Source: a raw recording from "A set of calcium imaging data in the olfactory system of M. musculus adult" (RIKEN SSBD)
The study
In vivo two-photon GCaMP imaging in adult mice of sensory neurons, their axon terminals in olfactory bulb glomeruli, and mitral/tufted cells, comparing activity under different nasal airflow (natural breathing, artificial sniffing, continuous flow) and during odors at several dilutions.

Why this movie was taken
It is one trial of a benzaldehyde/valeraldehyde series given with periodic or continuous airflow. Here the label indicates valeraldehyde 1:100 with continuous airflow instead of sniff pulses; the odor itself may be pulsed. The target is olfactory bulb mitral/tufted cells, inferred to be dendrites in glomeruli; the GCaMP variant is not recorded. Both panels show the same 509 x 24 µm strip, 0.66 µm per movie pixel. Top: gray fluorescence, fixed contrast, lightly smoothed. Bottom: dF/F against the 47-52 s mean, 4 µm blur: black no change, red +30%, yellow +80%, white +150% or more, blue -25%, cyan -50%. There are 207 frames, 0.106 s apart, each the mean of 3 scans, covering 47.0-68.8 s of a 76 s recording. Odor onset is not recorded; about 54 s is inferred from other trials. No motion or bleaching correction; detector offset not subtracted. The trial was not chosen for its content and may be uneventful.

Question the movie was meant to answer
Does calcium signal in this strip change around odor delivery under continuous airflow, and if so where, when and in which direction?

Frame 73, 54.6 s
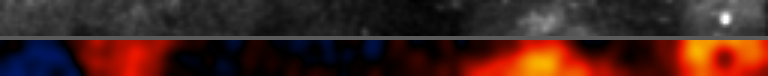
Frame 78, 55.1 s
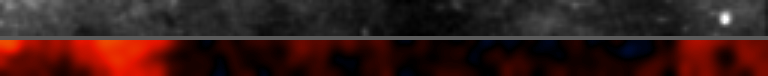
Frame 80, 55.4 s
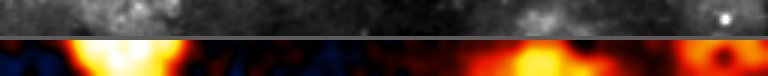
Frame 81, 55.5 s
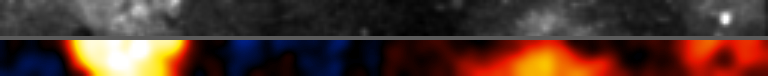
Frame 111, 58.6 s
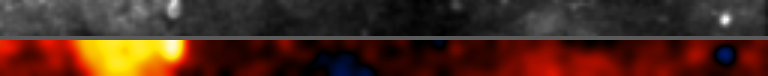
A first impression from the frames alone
The same odor may raise these tufts under continuous flow and lower them during sniffing. Here both tufts rise from a quiet baseline to about 60-105% and 40-50%. The comparison in the notes says that in the sniffed trial they already pulse with clean-air sniffs and fall about 8-9% below that mean with odor. Inference: response sign may depend on ongoing airflow drive, through an occupied dynamic range, competition between mechanical and odor input, or recruited inhibition. It is one trial per condition, and dF/F is measured against different baselines.

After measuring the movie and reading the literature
Odor's up-or-down effect partly reflects the starting level
In two patches of a mouse's smell centre one odor seems to excite under steady airflow and to lower activity during sniffing, at least partly because sniffing clean air already drives those patches; a real difference in the response itself is not excluded.

Not available or against first: there is no flow or valve record, no blank, and one valeraldehyde trial per mode. The test that would have reduced the finding to a baseline effect, equal absolute fluorescence in both modes, failed for valeraldehyde: continuous is higher in 3 of 3 ROIs, and no measured scale factor makes them equal.

Two glomerular regions, sampled by three ROIs, pulse with clean-air sniffs. Valeraldehyde raises them by 52%, 26% and 27% under continuous flow, and changes them by -10%, -9% and -2% during sniffing. The observation is confirmed.

Does odor act in opposite directions? Probably not in that simple sense. The dF/F zero is a quiet floor in one trial and the mean of ongoing pulses in the other. Within the sniffed trial alone, the odor mean lies above the clean-air cycle minimum in 3 of 3 ROIs, by 25%, 7% and 9%. On the most likely common scale (1.39), baselines differ more (total-F ratios 0.69-0.83) than odor levels do (1.06-1.17). With a factor of 1.2 the reverse holds, and region estimates range from 1.03 to 1.49. I therefore put only 60% on the baseline being the larger part. Benzaldehyde supports it: levels agree within 14% in 6 of 6 ROI-trial comparisons although dF/F differs, but a sign flip appears in just 1 of 3 ROIs.

A real response change remains. In the sniffed trial valeraldehyde scales pulse amplitude to 0.71 in tuft1 and 0.84 on the left of tuft2, but to 1.15 on its right: 2 of 3 shrink. Benzaldehyde cuts pulses to 7-22% in 3 of 3, with no recovery by the end of the record. These are within-trial facts; receptor, terminal or circuit cause is untested.

The stimulus is itself ambiguous. The continuous trial's response pulses at 0.602 s and only during odor, so odor may be pulsed in steady flow, or sniff-like flow or valve pressure may accompany it.

Averaging three scans, blurring and excerpting act alike within a trial and do not make the signs or pulses; 106 ms frames do blunt peaks. Per-movie display scaling could have produced much of the apparent absolute difference, and is the weak point.

The nearest opened paper, PMC3027679, already shows that pulsed clean air drives the bulb while continuous flow gives no slow LFP rhythm. The probable source, Iwata et al. 2017, could not be opened. What is left is a two-tuft, one-animal contrast: a change of sign that depends partly on the reference, plus partial, odor-specific loss of sniff pulses.

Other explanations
(1) Different stimulus: during odor the 'continuous' drive itself is pulsed at the sniff period (odor pulses in steady flow, or sniff-like flow or valve pressure). For: scaled pulse amplitude 0.134, 0.046 in movie 93 against 0.135, 0.0485 for clean-air sniffs in 94 (2 of 3 ROIs); tufts lead the patch by 69-85 ms in 93 but 3-26 ms in 94 odor. Against: third ROI 0.047 versus 0.035; the match depends on the scale factor; the lag may be odor latency; the label says continuous. Benzaldehyde cannot decide: tuft pulses are nearly absent in both modes. About 35%; can coexist with the best explanation.
(2) Genuine state-dependent response (occlusion, competition, adaptation, recruited inhibition) as the main cause. For: continuous odor level higher in 3 of 3 at every region's scale factor; 2 of 3 valeraldehyde ROIs and 3 of 3 benzaldehyde ROIs lose pulse amplitude. Against: benzaldehyde mean levels agree across modes; one valeraldehyde ROI gains amplitude; one trial per mode, with file order 93 then 94. About 35%.
(3) Processing, motion or focus creating the signs: under 5%. Could set the size of the cross-movie difference: yes.

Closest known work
Nearest opened: PMC3027679, rat bulb with controlled airflow. Same: pulsed clean air drives bulb rhythm, continuous flow gives no slow LFP rhythm, flow rate changes odor responses. Differs: electrophysiology; no continuous-versus-pulsed odor sign comparison in the passages read. What is left as new: only the two-tuft contrast for one odor and its dependence on reference level.
PMC8059884 (opened): M/T suppression usually accompanied by reduced glutamate drive; no flow-mode comparison in the passages read.
PMC13116878 (opened): airflow contributes to glomerular basal activity; cites airflow responses in about 50% of glomeruli for OSN axons and 80% for mitral dendrites.
PMC7378796 (opened): sniff-locking of OSNs, MCs, TCs; cites Iwata 2017.
PMC5719977 (abstract only): mitral responses on odor backgrounds.
Iwata et al. 2017: not opened.

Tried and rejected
My first draft compared valeraldehyde in total F with benzaldehyde in offset-subtracted gray, and called the valeraldehyde difference close to scale error and the refutation criterion largely met. Recomputed on one measure this fails for valeraldehyde and is withdrawn.
Reading gray directly across movies: rejected, scale differs.
One exact scale factor: rejected; regions range 1.03-1.49, and some low ones (x 470-500, 270-320) lie in columns that follow sniffing in movie 94, so may be biased low.
Steady plateau in continuous mode: rejected, it pulses.
'Odor shrinks tuft pulses' as a general statement: rejected for valeraldehyde, 1 of 3 grows.
Phase-shift claims across movies: not made, no common clock.
Total F relies on an offset inferred from dF/F slopes that varies by ROI (0.120-0.136 in 93, 0.085-0.103 in 94), and the added offset compresses ratios toward 1.

